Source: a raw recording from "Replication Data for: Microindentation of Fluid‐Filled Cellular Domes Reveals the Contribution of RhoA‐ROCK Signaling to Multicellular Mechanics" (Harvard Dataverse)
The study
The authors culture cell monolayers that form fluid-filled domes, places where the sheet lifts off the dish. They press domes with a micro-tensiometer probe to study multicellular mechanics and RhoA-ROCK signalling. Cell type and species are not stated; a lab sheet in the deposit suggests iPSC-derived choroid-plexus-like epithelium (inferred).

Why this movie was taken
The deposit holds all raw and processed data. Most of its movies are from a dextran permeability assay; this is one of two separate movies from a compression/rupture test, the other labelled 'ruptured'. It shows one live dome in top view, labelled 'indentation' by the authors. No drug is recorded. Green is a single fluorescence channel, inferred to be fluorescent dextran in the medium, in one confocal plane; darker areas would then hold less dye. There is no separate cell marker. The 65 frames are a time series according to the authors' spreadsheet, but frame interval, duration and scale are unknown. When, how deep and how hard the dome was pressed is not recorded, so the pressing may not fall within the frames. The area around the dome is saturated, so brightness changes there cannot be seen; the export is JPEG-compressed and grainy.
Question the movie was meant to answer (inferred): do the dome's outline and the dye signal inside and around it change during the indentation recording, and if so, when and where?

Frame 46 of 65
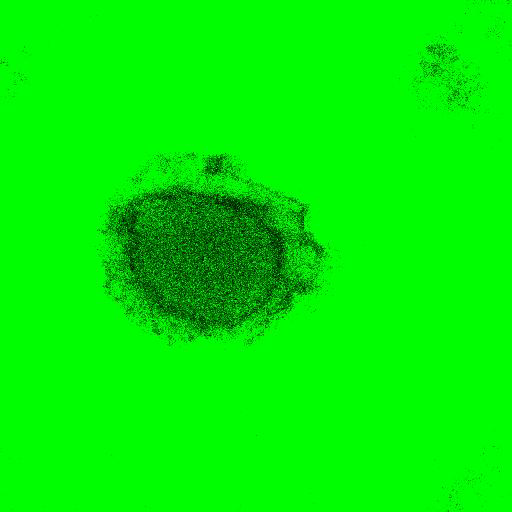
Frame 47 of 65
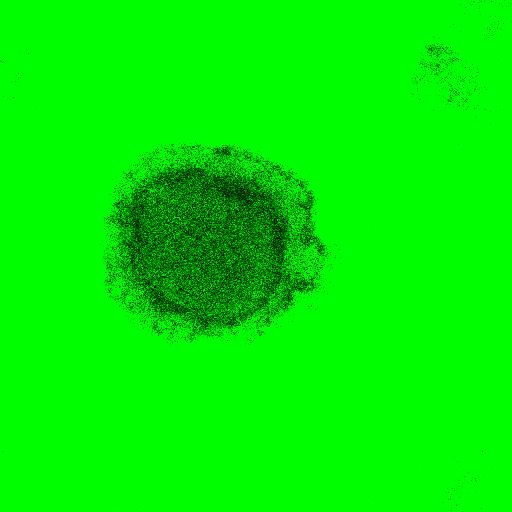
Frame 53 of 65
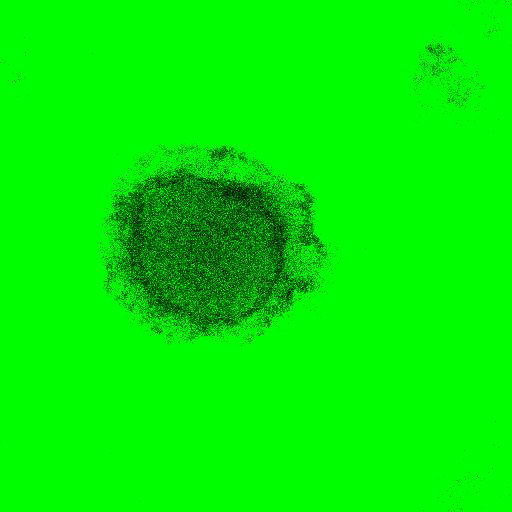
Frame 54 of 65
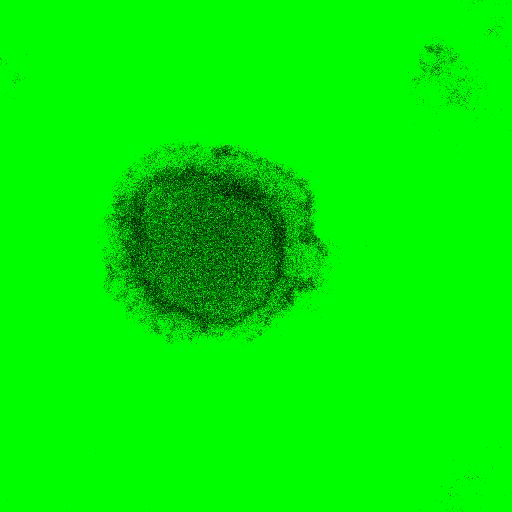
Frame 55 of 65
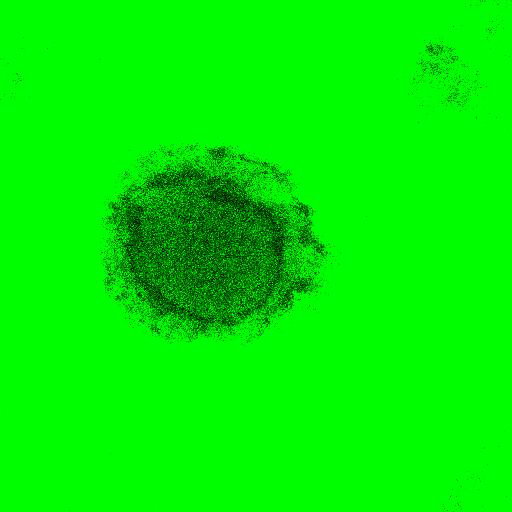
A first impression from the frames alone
Three single-frame apparent dents (46, 53, 55), each followed by full recovery of shape in the next frame. Seen: after 45 quiet frames, part of the wall looks flattened or kinked in one frame, and the rounded outline is back in the next. Inference: the outer margin and opposite wall move the same way at the affected level while the later-scanned wall holds nearly still, so a specimen jolt during a line-by-line scan is the leading reading. A real, rapid and fully elastic dent by the probe is the competitor. It matters because the file is labelled 'indentation', and treating these shapes as true deformations would give false strain and recoil values.

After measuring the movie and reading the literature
Apparent dome dents are mainly mid-scan jolts
A cultured tissue blister looks dented in three single frames, but in two of them the whole width of the picture shifted together as if the sample was knocked while being scanned, and the third is probably the same but not settled.

Some tests could not be run: there are no fixed beads, probe log or scan metadata. One test came out against the simple reading: frame 55 does not fit one shift per scan line.

The observation is real. The dome keeps a steady shape for 45 frames, then looks flattened or kinked in 46, 53 and 55, and round again one frame later. Upper-dome difference jumps to 42, 17 and 24, against 6.3-8.9 in all other frames up to 59 (pictures).

Was the tissue dented, or did the sample move while it was scanned line by line? If the sample moved, everything on one line should shift together: inner wall, outer margin and flank bulge. This holds in 2 of 3 dents. In 46, shifts learnt without a segment still predict it: left margin 753 to 109, right 1616 to 97. In 53 the left margin improves from 164 to 108 and the right from 766 to 187; local dents imitating this event make the left margin 4-7 times worse. A synthetic jolt fits 53 better than the real frame does, so something more than sideways motion is present.

In 55 the left margin is strongly disturbed (424, against 37-52 for a right-wall dent and 405 for a jolt), so the event is not confined to the apparent dent. But the rest of the line does not predict it (ratio 0.93-1.23, against 0.15 for a jolt). Focus change, a broad real deformation or a mixture could explain that.

Evidence away from the wall supports a knock. After 46 and 60 the dome base and a distant cell group both stay about 0.8-1.0 px further left, beyond any quiet-window step (0.25 and 0.32 px). The step at 53 is marginal and that at 55 is not resolved singly; together they exceed the quiet range. In 46 the distant group, on earlier lines, is near its old position while the dome base has moved. Frame 60, not listed by the first reader, throws the distant group about 14 px left while the dome carries a small offset.

The ruptured-dome movie shows no such event in frames 5-70, where a 3 px synthetic jolt would show; with one movie this says little about cause.

What struck the sample is untested; the manipulator is plausible. The paper could not be read; the record is silent. Scan-motion distortion and the false strain it causes are established (PMC6201912; PMC6541586). This is an ordinary artefact, with frame 55 unresolved. Frames 46, 53, 55 and 60 should be left out of strain or recoil measurements from this file.

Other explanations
Local elastic dent by the probe as the main cause: 46 about 1%, 53 about 5%, 55 about 12%. For: the file label; in 55 left and right do not follow one shift per line, which is the first reader's own refutation criterion. Against: in 55 the far margin is disturbed as much as in a synthetic jolt and about ten times more than in a right-wall dent. A very broad dent is less well excluded: in a check a wide synthetic dent also improved in part (held-out right 813 to 463, left 381 to 328, middle 2658 to 1045).
Jolt plus a small real deformation: about 25% for at least one of the three. For: residual left in the middle (236, 400 and 280), well above synthetic jolts (130; 98 and 107). Against: focus change, motion within a line and an averaged reference also leave residual.
Focus motion only: about 3%. It cannot give lasting sideways steps, but may accompany the jolt; brightness dips at 40 and returns at 46/47.
Scanner or line-timing fault rather than a moving specimen: about 5%, same conclusion for strain; not testable without metadata.
Decoding fault: under 1%, inference from the smooth trajectories.

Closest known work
Nearest opened: PMC6201912 (passages): motion during one raster frame gives compression or expansion along the slow axis and shear along the fast axis; lines or strips are treated as rigid. Same mechanism and same test; differs in specimen (retina) and source of motion.
PMC6541586 (opened, passages): in scanning electron microscopy, specimen drift and scan line shifts create artificial strain if ignored. Same warning; different instrument.
PMC10690596 (opened, passages): AFM indentation of MDCK domes, a real dent by another method; no scan-jolt issue in the passages read.
PMC13289718 (abstract only): rolling-shutter distortion in scanning instruments.
What is left as new: nothing biological; only that these particular frames of this file are affected.

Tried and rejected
Independent left and right line fits: poor cross-prediction in 55 (left 402 to 682, right 1599 to 1952), mixed in 53 (674 to 498, 1245 to 350), good in 46 (1758 to 262, 2619 to 568); too ambiguous on texture-poor lines to decide alone. Smoothed fit with left-out segments and generic dents, then event-shaped dents and jolts for 53 and 55, two references, two smoothing strengths: 53 held, 55 did not. Per-row vertical shift of the patch in frame 60: unreliable, not used. Quiet-window test of the lasting steps: 46 and 60 held, 53 marginal, 55 not. The r = 0.95 between base and patch comes mainly from a few steps, so it is not independent evidence for each event. Vibration frequency: not claimed, line time unknown. Ruptured movie frame 37: small change near the dome, no clear shift. Raw-data handling: one confocal plane, no projection or averaging recorded; line-by-line acquisition itself is the proposed source. Saturation and JPEG compression hide the surround and raise residuals but would not produce these smooth shifts (inference).

